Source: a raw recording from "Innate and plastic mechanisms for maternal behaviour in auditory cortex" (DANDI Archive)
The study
Isolated mouse pups emit ultrasonic distress calls, and virgin females can come to retrieve them while co-housed with a mother and litter. The authors imaged calcium in excitatory or inhibitory neurons of auditory cortex while playing tones, pup calls, or calls morphed to be faster or slower. They ask how much of the cortex's sensitivity to calls is innate and how experience and oxytocin shape it.

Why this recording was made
It is one of many. NV37 was imaged before co-housing, at first retrieval and 24 h later; this is the 24 h session. The sounds were calls with changed intervals between syllables. The session name includes 71b, listed as a prototypical call; the numbers after it are not explained. Sound times are not stored. One grey panel shows excitatory neurons in vivo; a cell brightens as calcium rises with firing. The indicator's name and the scale are not recorded. Frames are 0.256 s apart; the 59 s clip is an excerpt (raw frames 453-686 of 820), so 0 s is not the recording's start. A 3-frame running mean (0.8 s) blurs fast changes; contrast is fixed (gamma 0.7). Motion and bleaching are uncorrected, and the picture may be rotated or mirrored. Nobody chose the clip for its content; it may be uneventful.

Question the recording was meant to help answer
How do excitatory neurons in auditory cortex respond to pup calls of different tempo at this stage of co-housing?

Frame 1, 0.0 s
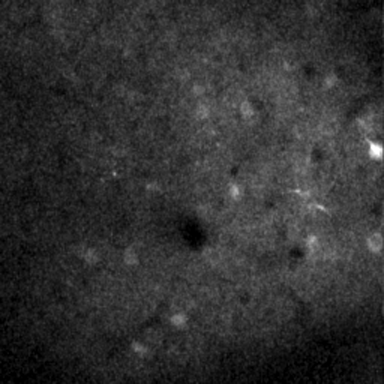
Excitatory neurons of auditory cortex sit here in a mesh of dendrites and axons, the neuropil, which gives the diffuse glow between the cell bodies. When such a neuron fires, voltage-gated channels let calcium in and the indicator brightens; calcium is then pumped out over roughly a second, so each flash is a slow, smoothed report of spiking. In auditory cortex generally, firing to sound is sparse, and inhibition and synaptic adaptation help set which syllable rates a cell follows. The experiment varies the interval between pup-call syllables, asking which tempos these cells follow one day after this female first retrieved.

At this moment the population looks mostly quiet: perhaps a dozen somata stand only slightly above the neuropil, and some are rings, as expected when indicator fills the cytoplasm but not the nucleus. One soma with a process is far brighter than the rest, and two short neurite segments, probably dendrites, shine near it. One frame cannot say whether these are firing or simply hold much indicator, or, for the soma, chronically high calcium. The large dark oval is probably a blood vessel, which contains no indicator; smaller dark spots may be vessels or unlabelled cells. Whether a call is playing is unknown.

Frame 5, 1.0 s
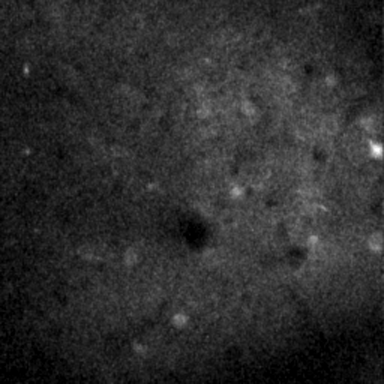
Calcium is falling in a neuron and in dendrites that were active before this excerpt began. The brightest soma, at the edge of the imaged tissue, loses about a fifth of its signal in this first second, and its process shortens as it dims. The two neurite segments fade in step, one almost completely, as expected when pumps clear calcium after spiking. A slip in depth would replace the surrounding tissue as well, but the quiet somata, the neuropil and the vessel keep the same pattern, and the small dark gaps vary only within noise. Heavy indicator loading alone would not decay like this, so the soma's brightness probably reports recent firing.

Two small spots far from these cells brighten within about half a second, in tissue that otherwise stays the same. They are probably short pieces of axon or dendrite admitting calcium as a spike or a local event passes, although their parent cells cannot be seen. No group of somata brightens together, so no call response is evident.

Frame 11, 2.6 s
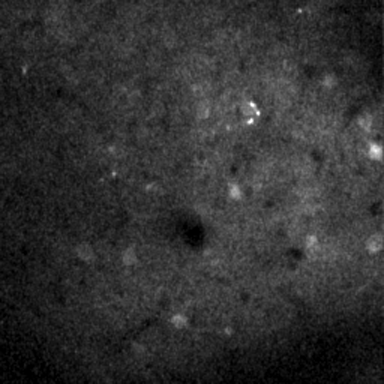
Calcium now enters a beaded neurite that curves past an upper soma, beside a dark crescent. Three intense puncta along one side of that soma are absent at 1.0 s, clear by 1.8 s and brightest near 2.6 s, with a fainter bead a little farther along. The soma they border hardly brightens, and a spiking neuron would normally fill its whole cytoplasm with calcium, so the puncta probably belong to another cell's axon or dendrite. Boutons of a passing axon would look like this, since calcium enters them with each spike. Autofluorescent granules or indicator aggregates would not appear within a second while the tissue around them stays unchanged.

The plane seems steady: the vessel, quiet somata and dark gaps keep their places and contrast. Other small spots that brighten far away are therefore more likely brief calcium entry in fine neurites than new structures drifting into focus. Meanwhile the brightest soma and the remaining neurite segment keep dimming, as clearance would predict. No group of somata brightens together, so no call response is evident.

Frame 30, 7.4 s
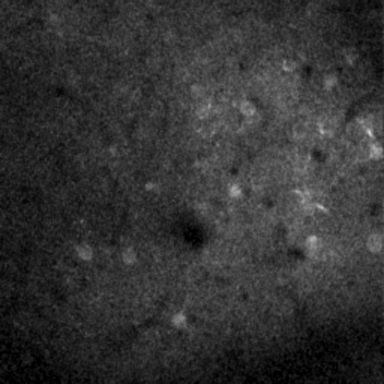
A dendritic arbor takes up calcium while the excitatory somata show no shared rise. Several branches that converge on one region of neuropil brighten within about half a second, from 6.7 to 7.2 s, together with a process beside the brightest soma. They include the segments seen fading at the start. In layer 5 cells of visual cortex, sibling dendrites of one neuron almost always light together (PMC6974354), so this may be one cell's tree whose soma lies outside the plane, although several neurites could overlap here. The brightest soma does not brighten with it, so it is probably not the source. The quiet tissue around the arbor keeps its pattern, which makes refocusing a poor explanation.

The three puncta lose half their brightness within about a second of their peak and are nearly gone by 6 s, decaying in place beside a soma that remains visible. That fits calcium being cleared from a neurite.

The brightest soma dims throughout, falling to half its starting signal by about 3 s, as expected after a burst. No response to a call can be identified.

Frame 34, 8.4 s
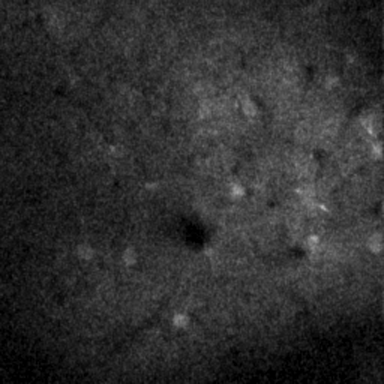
The dendritic arbor is now losing calcium, branch by branch, while the excitatory somata stay quiet. A short segment beside a dark gap falls to about a quarter of its peak by 8.2 s and a small profile farther away nearly disappears, whereas the thicker central branches keep most of their signal. Fine branches have more membrane for their volume, so pumps can empty them sooner; a smaller calcium load in those branches would look the same.

The process next to the brightest soma also falls steadily. The farther of two somata beyond the large vessel dims modestly after several seconds at a slightly raised level, while the nearer one stays at its baseline.

The dark gaps and the outlines of quiet somata vary no more than the noise, so a focus change is not needed to explain the fading. The compact mid-field soma and the one far below it hold steady, which shows that the dimming is confined to structures that had been active. It should not be read as call-evoked suppression.

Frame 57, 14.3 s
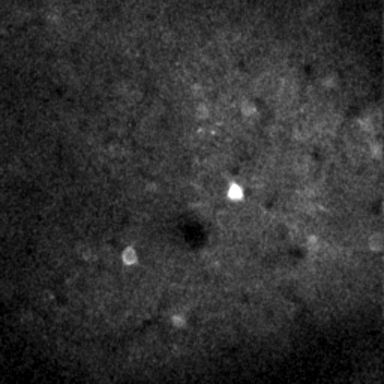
Two excitatory neurons now fire strongly. The compact mid-field soma and a soma beyond the large vessel both stay dim through 13.3 s, then brighten sharply from about 13.8 and 14.1 s, the first far more strongly. A rise this fast probably reflects a burst of spikes opening voltage-gated calcium channels.

Each active cell brightens where it already sat, while the vessel and most other somata barely change. The cell beyond the vessel lights as a ring around a dark nucleus, with a short stub that may be the base of a dendrite, so calcium rose throughout its cytoplasm. The mid-field soma is too bright to tell whether its nucleus is spared.

They were preceded by a weaker event: a faint soma near the margin of the field, indistinguishable from background before, brightens from 9.7 s, peaks near 10.2 s and decays over the next two seconds, the course expected of a modest burst.

Small spots near the upper somata also begin to brighten just after the pair, probably active neurites.

The pair rise within the same second, which could reflect shared input, including a call, or coincidence. Most neighbours stay quiet, as expected of sparse auditory cortical firing (PMC2214813). Only repeated rises locked to known sound times would show a call response.

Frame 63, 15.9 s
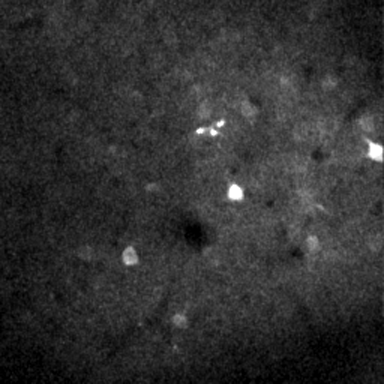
A third excitatory neuron now fires, while the two that lit earlier keep high calcium. The new cell, at the edge of the imaged tissue, is dim until about 15.1 s, then brightens steeply to 15.9 s along with a short process, probably a dendrite base. Its immediate neighbour barely changes, so a burst of spikes explains this well. It rises about a second and a half after the mid-field soma, which argues against one common onset, although a multi-syllable call could recruit cells at different times.

The compact mid-field soma and the ring-shaped cell stay bright for over 1.5 s, suggesting continued spiking or slow calcium clearance; saturation could hide decay in the first.

The spots near the upper somata climb steadily until about 15.9 s and form beads on a faint strand. Two more spots below the ring-shaped cell flash at 14.6 s. Their gradual rise in tissue that otherwise keeps its pattern makes active axon or dendrite segments, with calcium building up over repeated spikes, the likeliest reading. Some may belong to the cells now firing, but no process links them.

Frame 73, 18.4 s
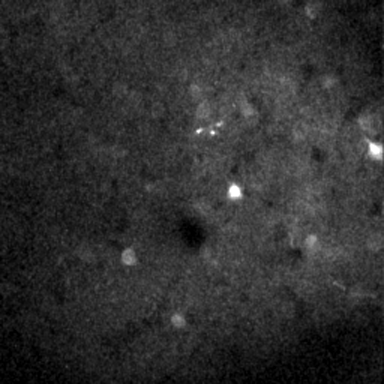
The three neurons that fired are now clearing their calcium, with no new burst among them. The ring-shaped soma beyond the large vessel dims steadily, its nucleus more slowly than its cytoplasm, so the contrast between them falls. The saturated areas of the compact mid-field soma and the edge cell shrink. Somata that had not fired, such as the one far below the vessel, hold roughly steady, so clearance explains the fall. It takes longer than the one second I first gave for calcium removal, suggesting a slower indicator, large calcium loads or some continued spiking.

The beads near the upper somata dim in place too, halving by about 18.2 s beside somata that remain unchanged, as expected of an active neurite recovering.

Fine neurites elsewhere join briefly. The dendritic arbor seen at 7.4 s shows a weaker rise near 16 s and fades by 17.7 s, and a thin strand near the tissue edge brightens from about 17.4 s. Just before 18.4 s a ring-shaped soma at the upper margin of the field also starts to brighten. These small, separate events suggest scattered firing rather than one population response, and the decay alone cannot tie any of it to a call.

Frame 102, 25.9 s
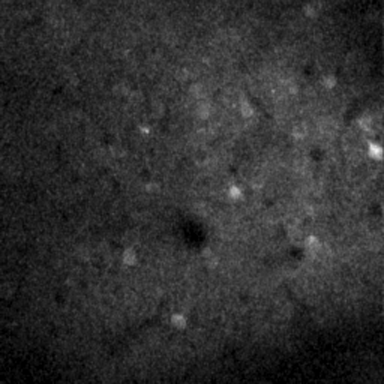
The edge cell fires again while the other active neurons keep clearing calcium, and two further neurons join weakly. The edge cell dims until 22.8 s, then doubles its signal by 23.8 s as its process reappears; its neighbour stays flat, so new spikes explain this well. The mid-field soma makes a smaller rise within about a third of a second of it, interrupting an otherwise steady fall, so its slow decay partly reflects extra spiking. The ring-shaped soma beyond the vessel fades towards the neuropil, and the soma far below holds nearly steady.

Next to the mid-field soma, a neuron lights as a ring around its nucleus from about 19 s, with further small rises near 21.5 and 23.7 s. A ring-shaped soma at the upper margin rises at 18.4 s and more strongly at 21.3 s, then decays. Both are modest, as a few spikes each would produce.

The beads dim in place and are nearly lost by 23.3 s, consistent with recovery of an active neurite. A spot elsewhere flashes from 24.3 to 26 s, probably brief calcium entry in another neurite. Firing is thus spread across several cells at different times, with no common call-locked response.

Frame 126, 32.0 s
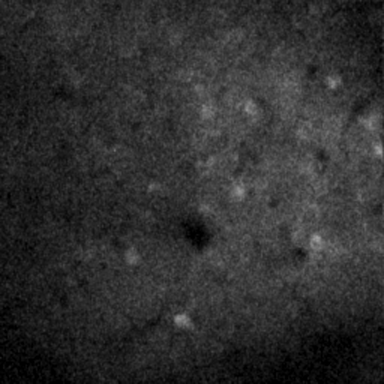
The neurons that fired strongly are settling back towards rest, and one other neuron fires weakly. The edge cell loses calcium steadily from 25.9 s to about 30 s while the neighbouring soma and the soma far below the vessel hold roughly steady, so clearance explains the fall. The compact mid-field soma fades as well, and by 32.0 s barely exceeds its quiet neighbours.

A soma near the upper dark gaps roughly doubles its signal above the neuropil between 28.4 and 29.2 s, then decays over about two seconds without changing shape. That quick rise and slower fall is the signature of a few spikes.

The isolated spot that appeared at 24.6 s is gone by about 27 s. A thin neurite can clear calcium faster than a soma because of its large surface for its volume, and the tissue around the spot does not change.

At 32.0 s the vessel and somata briefly shift sideways together by about a tenth of a soma's width, probably a movement of the animal, carrying the edge cell partly out of the imaged field, so its final dimming is not purely physiological. Nothing here indicates a call response, though quiet cells could also spike below detection.

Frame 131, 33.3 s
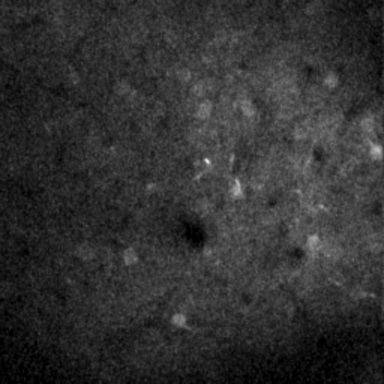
Fine neurites take up calcium across the network just after the brief sideways jolt, and no soma fires strongly. An intense spot with a short segment and a thin line running down to the compact mid-field soma appear at about 32.3 s and peak near 33 s. By 33.3 s the branches of the dendritic arbor seen earlier, and a strand near the tissue edge, are brightening as well. The arbor and the strand have each lit before at the same places, so they are probably lasting structures that are active again.

The mid-field soma itself hardly brightens. The narrow streak at its top is probably a dendrite, either its own or one crossing it, that carries calcium separately from the cell body. The slim process by the soma far below lasts only while the tissue is displaced, so it may be a momentary change of plane; the spot, line and arbor persist after the tissue returns at about 32.8 s.

The edge cell regains brightness and its process as it moves back into the field, with at most a small calcium rise. Movement or arousal could drive dendrites together after a jolt, as could a sound, but no call response is identifiable.

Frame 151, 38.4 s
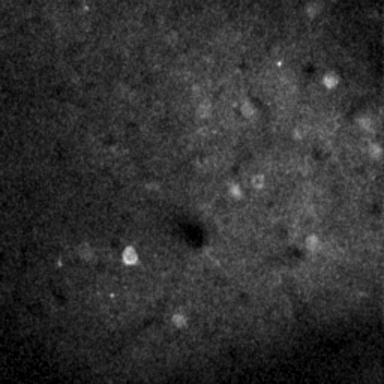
Several excitatory neurons fire within about four seconds. The ring-shaped neuron beyond the large vessel, the cell that lit at 14.3 s, is dim through 35.3 s, brightens steeply to 36.1 s and climbs in a second step by 36.9 s, its cytoplasm bright around a dimmer nucleus. The vessel stays put, so bursts of spikes are the best explanation.

Others join more weakly. Its partner beyond the vessel rises from 34.3 s as a ring with a process, a soma at the upper margin from 34.8 s, and a cell near the lower dark gap from 35.6 s, almost with the ring-shaped cell. A soma near the upper dark gaps and the ring beside the mid-field soma rise together near 37.6 s. Each brightens in place and then begins to decay.

Isolated spots flash in the same period: one by the soma far below from 34.6 s, others below and beyond the ring-shaped cell that peak near 36.6 s. They are probably active neurites, but no visible process links them to that cell. The dendritic arbor holds its calcium until about 35.3 s, then clears.

This cluster suggests shared drive, from effective sounds or a change in network state; without sound times, neither can be chosen.

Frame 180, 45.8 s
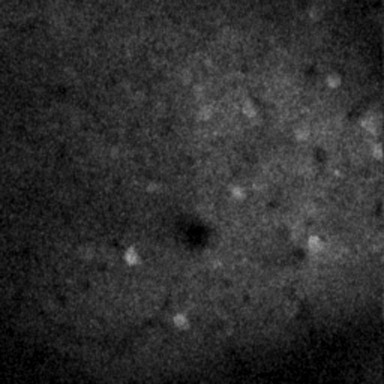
The ring-shaped neuron beyond the large vessel fires a second and larger burst, then clears its calcium. After wavering between 37 and 39.2 s, its soma nearly doubles in brightness by 40.2 s, so the rise is a fresh burst rather than the end of the first one. It holds to about 41 s and then dims steadily, becoming modest by 45.8 s, while the soma far below holds roughly steady.

The soma near the upper dark gaps also fires again from about 39.4 s, peaking at 39.9 s, within half a second of that burst, and fades over the next two seconds. The two cells may share input here, although one coincidence could be chance.

The ring-shaped cell's nucleus fills in near 40 s and then stays brighter than the cytoplasm as the cell dims. Calcium probably spread into the nucleus, where some indicator must be present, and left it more slowly; in hippocampal neurons somatic calcium readily enters the nucleus (PMC1950097).

The ring beside the mid-field soma and the isolated spots decay by 39.7 s, as brief activity would. No other soma joins convincingly, and there is no demonstrable link to a call.

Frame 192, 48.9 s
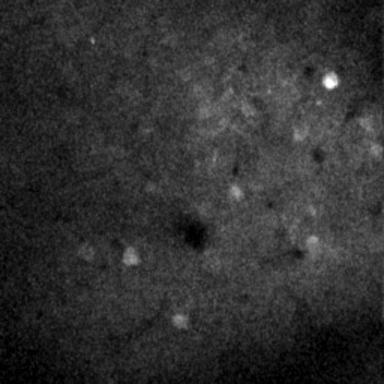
A soma near the edge of the imaged tissue, beside a small dark gap, now fires strongly; it is the same cell that fired near 39.4 s. It stays dim through 47.1 s, brightens steeply by 47.9 s and climbs to 48.9 s. The gap and its neighbours persist without a comparable change, so a spike burst fits well, and the continued rise suggests more spikes or slow indicator kinetics. The cell looks filled, without a dark nucleus, but saturation could hide one. A faint spot at its margin just before the jump may be a dendrite, though a link is unproven.

The ring-shaped neuron beyond the vessel interrupts its decline with a small burst: its signal rises by about half between 46.1 and 46.9 s, mainly in its cytoplasm, then decays by 48.9 s. The mid-field soma shows an even smaller rise near 47.4 s.

A separate spot flares at 46.3 s and is gone by 47.4 s, and others elsewhere flash within the next second, probably brief calcium entry in neurites.

Only the one soma fires strongly, with weak activity in two others, so firing remains sparse and has no evident link to a call.

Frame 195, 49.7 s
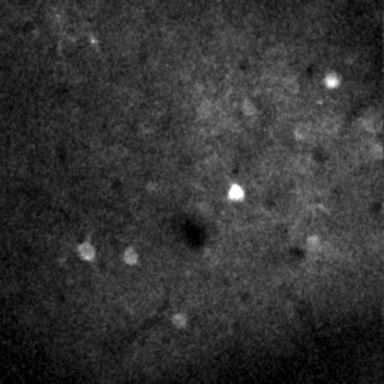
Two more excitatory neurons now take up calcium within the same half second. The compact mid-field soma fires again, some 35 s after its first strong burst: it is only modestly raised at 49.2 s, then climbs steeply to saturation by 49.7 s. The faint soma beyond the large vessel, partner of the ring-shaped cell, brightens from 49.2 s to several times its resting level. Its cytoplasm forms a ring around a dimmer nucleus, and a process, probably a dendrite, extends from it. The vessel and the neighbouring soma beyond it hold nearly steady, so spiking explains both rises.

The cell that fired near 47.9 s dims slightly, beginning to clear calcium.

Fine processes light at the same time. Branching strands in a distant part of the field brighten around 49.4 s, and the curved dendritic branch that has been active before rises again near the mid-field soma, although neither can be traced to the firing somata.

Near-coincident onset in two somata and several neurites again hints at shared input, but a call cannot be told from spontaneous activity.

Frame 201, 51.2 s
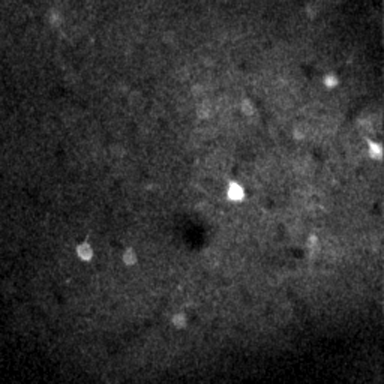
The edge cell fires again, a little over a second after the compact mid-field soma. It is dim through 50.2 s, starts to brighten at 50.4 s and is intense by 50.7 to 51.2 s, together with the process at its apex, probably a dendrite base. Its immediate neighbour hardly changes, so a burst of spikes is the best explanation.

The mid-field soma led the edge cell by a similar delay near 14 to 16 s. But near 23 s the edge cell rose as early as the mid-field soma, or slightly earlier, so the order is not fixed. Shared input, from a call or from spontaneous network activity, remains possible, and so does chance.

The partner soma beyond the vessel dips after its first rise and then fires again from about 50.9 s, close to the edge cell's burst, and its rim and process brighten with it. The mid-field soma stays saturated, hiding any decay, while the cell that fired at 47.9 s keeps dimming as it clears calcium. The neurites that lit at 49.7 s fade, as expected once calcium is pumped out. Firing is now spread over four cells within about four seconds.

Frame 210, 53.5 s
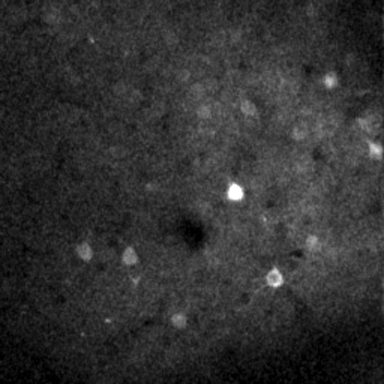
Another excitatory neuron now fires strongly, near the lower dark gap; it is the cell that rose weakly at 35.6 s. Its soma is indistinguishable from neuropil through 52.7 s, emerges as a ring by 53.3 s and is intense by 53.5 s. Its cytoplasm brightens around a darker nucleus, and thin processes, probably dendrites, light with it as calcium spreads through the cell. The nearby soma hardly changes, so a spike burst best explains the jump.

It rises roughly 2.5 s after the edge cell. No such third step was noted after the similar pair near 14 to 16 s, so this is not a simple repeat of one fixed sequence.

The edge cell is already clearing calcium, dimming steadily from 51.7 s, while the mid-field soma stays saturated. Beyond the large vessel, the partner soma peaks near 51.5 s and then loses its rim and process as it clears calcium, while the ring-shaped cell beside it rises slightly. A forked neurite and two spots flash within the same half second as the new cell, probably active neurites sharing its drive or belonging to it, but unconnected in this plane. Without sound times, none of this firing can be assigned to a call.

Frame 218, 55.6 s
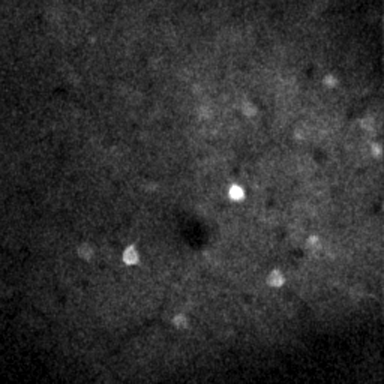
The ring-shaped neuron beyond the large vessel, the nearer of the pair there, now fires again. Its soma is steady through 54.8 s, starts to rise by 55.3 s and is clearly bright by 55.6 s, with a short process at its apex, probably a dendrite base. Its partner keeps dimming meanwhile and the vessel holds its place, so a spike burst is the likely cause.

The neuron near the lower dark gap peaks around 54.0 s, showing a long curved process, probably a basal dendrite or axon, then halves by 55.6 s. That is no faster than other small, unsaturated events here, so clearance alone explains it; the longer decays earlier included saturation and repeated spiking. Its thin process empties first, and its nucleus fills as the cytoplasm dims, as the ring-shaped cell's did near 40 s, probably because nuclear calcium lags behind.

The forked neurite fades within about a second. A strand near the tissue edge lights from about 54 s, in the place where it lit near 18 and 33 s, so it is probably one neurite active repeatedly.

The mid-field soma remains saturated and the edge cell keeps dimming. Firing is thus staggered over several seconds, with no demonstrable lock to a call.

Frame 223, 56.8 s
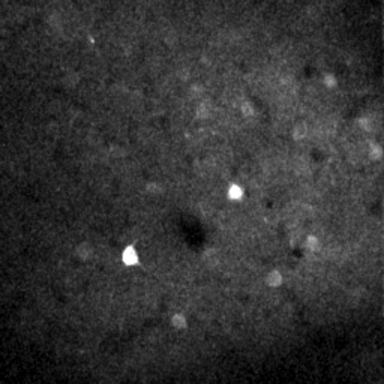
The ring-shaped neuron beyond the large vessel keeps loading calcium and is probably still spiking. Its soma climbs from 55.6 s to near saturation by 56.3 s, then holds, and its dimmer nucleus is almost lost. Saturation prevents telling how much calcium entered the nucleus and how much is glare. A fine process at its apex and another at its base, probably dendrites, stand out as the soma brightens. Its partner keeps fading and the vessel stays put, so a spike burst remains the best explanation.

It sits exactly where the cell active at 14.3 and 35.8 s sat, so this is the same neuron. It rose with the mid-field soma the first time but about six seconds after it now, which argues against a fixed sequence between them.

The mid-field soma's saturated area, shrinking since about 50 s, continues to contract, which shows that it is clearing calcium beneath the saturation. The cell near the lower dark gap also keeps recovering. A distant spot strengthens again at a place where it flashed near 50 and 53 s, so it is probably a repeatedly active neurite. No call response is identifiable.

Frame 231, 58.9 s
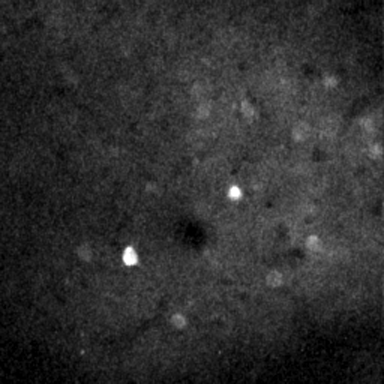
No further excitatory neuron fires strongly as the clip nears its end. The neuron beyond the large vessel holds near saturation through about 58.4 s, with only slightly dimmer patches by 58.6 to 58.9 s, too small a change to show that its spiking has tapered. The saturated core of the mid-field soma keeps shrinking, some nine seconds after its rise, another slow decay from a large calcium load.

The first cell's apical process fades by 57.9 s while its soma is still at peak and its basal process lingers. Thin dendrites can clear calcium sooner than a soma, and the two processes may have carried different loads. The neuron near the lower dark gap, which fired at 53.5 s, sinks back towards the neuropil, so its dimming is recovery. The distant spot vanishes by about 58 s, again brief, as expected of a fine neurite.

Across the clip, firing was sparse and staggered, with several cells active repeatedly. Without sound times, it cannot reveal whether pup calls, or their tempo, drove these neurons.

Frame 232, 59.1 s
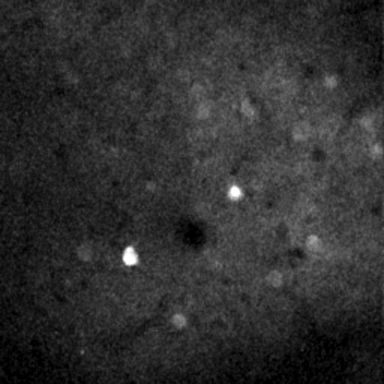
The excitatory network does not visibly change over this last quarter second, and no new neuron fires. The mid-field soma and the neuron beyond the large vessel keep high calcium, while the upper somata and the soma far below stay near their earlier levels. Calcium removal over several seconds, as seen after the earlier bursts, would barely register in one frame step, especially with neighbouring frames averaged together.

The neuron beyond the vessel is still largely saturated, so any fall in its calcium may be partly hidden. One upper soma looks slightly more diffuse and a nearby dark gap a little rounder, but these differences are within noise. The clip therefore ends with both cells still loaded with calcium and their recovery unseen, which says nothing about whether a call drove them.

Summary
Excitatory cortical neurons admit calcium when they spike, then clear it over seconds, so each flash is a slow report of firing. Most imaged cells stayed quiet, while at least nine somata fired, six of them strongly and others weakly. The edge cell was bright at 0.0 s and decayed over several seconds, probably after firing before the excerpt. A faint marginal soma rose at 10 s. The mid-field soma and the ring-shaped cell beyond the vessel fired near 14 s, the edge cell near 15.5 s and again, with a small mid-field rise, at 23 s. Between these and 30 s, a ring-shaped neighbour of the mid-field soma, a soma at the upper margin and one near the upper dark gaps fired weakly. From 34 to 40 s six somata were active, led by the ring-shaped cell (35.6 and 39.4 s). From 46 to 56 s the upper-gap soma (47.4 s), the mid-field soma and the ring-shaped cell's partner (49.2 s), the edge cell (50.4 s), a cell near the lower gap (53.2 s) and the ring-shaped cell (55.3 s) fired in turn. Beads, spots and dendritic branches also flashed and decayed in place. The plane stayed steady apart from a brief sideways jolt near 32 s, so most of these are probably calcium entering fine neurites.

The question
This movie alone does not answer it. Some excitatory neurons fire sparsely and repeatedly 24 h after first retrieval, as seen at 14.3, 35.8, 49.7, 51.2 and 55.6 s. Sound times and tempos are missing, so none of this can be called a response to a pup call or compared between tempos; it could all be spontaneous. One female at one session also cannot show what co-housing or oxytocin changed. An answer needs traces aligned to many repeats of each tempo, with the same cells followed across this mouse's three sessions.

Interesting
1. A dendritic arbor with no visible soma was bright at 0 s and lit again near 7, 16, 33 to 35 and 50 s, its branches rising nearly together. It may be one neuron's tree, perhaps a deeper cell's apical tuft, in which branches usually act as a unit (PMC6974354). I am fairly confident that the activity is real, less so that it is one cell. A stack in depth would trace it.

2. In the cell near the lower gap and in the ring-shaped cell, cytoplasm brightens first, while the nucleus fills later and then outlasts it (near 36 to 44 s and 53 to 56 s). Nuclear calcium may lag and linger, which could matter for activity-dependent gene expression. Confidence is moderate, because light from above and below the plane mixes in. Faster imaging at higher magnification would test it.

3. Firing clustered at about 34 to 40 s and 46 to 56 s, with few somatic events from 41 to 46 s. Arousal, network state or effective sounds could raise excitability together. Order within clusters varied: the mid-field soma led the edge cell by over a second near 14 and 49 s but not near 23 s, and in another recording of this field that day it often rose without it. Sound times, pupil and running measurements would separate these causes.

